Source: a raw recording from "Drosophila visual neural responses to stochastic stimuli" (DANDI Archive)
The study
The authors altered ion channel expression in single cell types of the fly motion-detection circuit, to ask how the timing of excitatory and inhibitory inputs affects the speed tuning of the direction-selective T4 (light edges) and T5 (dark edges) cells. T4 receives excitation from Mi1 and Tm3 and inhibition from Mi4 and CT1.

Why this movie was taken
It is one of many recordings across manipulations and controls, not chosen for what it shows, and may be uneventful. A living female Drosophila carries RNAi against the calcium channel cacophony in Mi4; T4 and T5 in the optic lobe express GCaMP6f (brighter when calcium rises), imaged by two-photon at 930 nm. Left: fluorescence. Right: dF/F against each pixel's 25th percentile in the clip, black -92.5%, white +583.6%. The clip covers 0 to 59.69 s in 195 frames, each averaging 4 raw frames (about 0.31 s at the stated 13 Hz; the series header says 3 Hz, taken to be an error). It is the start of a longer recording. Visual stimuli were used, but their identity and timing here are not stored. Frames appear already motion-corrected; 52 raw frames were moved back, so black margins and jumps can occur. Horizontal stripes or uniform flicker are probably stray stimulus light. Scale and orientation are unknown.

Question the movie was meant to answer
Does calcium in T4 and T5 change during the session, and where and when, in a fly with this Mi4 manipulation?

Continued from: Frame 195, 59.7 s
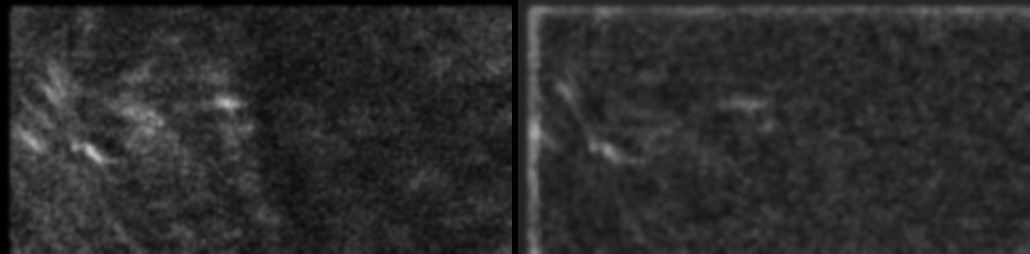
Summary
T4 and T5 compute motion direction by comparing inputs from neighbouring points in visual space. In T4, Mi4 supplies part of the GABAergic inhibition, which cacophony knockdown should weaken. Calcium in the imaged T4/T5 neurites was mostly low, interrupted by brief, ordered waves. Strands and nearby neurites rose from 8.3 to about 11 s. A strong wave then crossed an inner row of neurites away from its near end at 12.0 to 14.5 s, and again at 24.0 to 26.5 s. A second row, on the border, carried waves in the opposite direction at 32.9 to 35.1 s and 45.2 to 47.7 s. A ring of border neurites rose briefly at 17.5, 20.0, 21.5 and 23.1 s, and weakly at 39.1 and 40.6 s. The first neurites rose again from 57.8 s. Beyond the border, weaker waves accompanied those at 24 and 47 s. Uniform stray light rose at about 8 to 13 s, fell at 21.5 to 27 s, rose at 33 to 38 s, fell by 51 s and rose again at the end, so waves came as it changed.

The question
Yes: calcium changes in brief events, mainly between the strands and the border. Most apparent displacements were shifts applied to the stored frames; at the 12 and 24 s onsets the quiet tissue kept its place and sharpness. The drive is probably visual: the same light cycle appears in recordings of five other flies, including two labelled as genetic controls, and four of the five, both controls among them, show opposite waves near 12 and 34 s. Rising light points to T4 and falling light to T5, though the signals are not separated genetically. Events lasted about 0.6 s at half height in this fly and 0.3 to 0.6 s in the controls for the first wave. So weakened Mi4 release caused no obvious sustained activity or loss of ordered responses, but so few flies, without known edge speeds, cannot reveal a change in speed tuning, and dF/F would hide a steadily raised baseline.

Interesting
First, the inner row preferred one sweep and the border row the opposite, for both rising and falling light. They may be two adjacent lobula plate layers, which represent opposite directions and receive both T4 and T5 (PMC7069908). Confidence is moderate; the stored stimulus directions, or drivers for single T4/T5 subtypes, would test this.

Second, each clear rise of the border ring peaked about 0.3 s after a small sideways tissue shift, under mostly steady light. Fly movement may create image motion: retinal saccades activate direction-selective visual neurons (PMC10103069). Confidence is low, since depth changes could mimic it; tracking the retina and body, with a calcium-insensitive red marker, would decide.

Third, the dim neuropil beyond the border responded mainly to falling light, in waves of either direction. It might contain T5 dendrites of several subtypes, as the lobula does. Confidence is low; imaging T5 alone would test it.

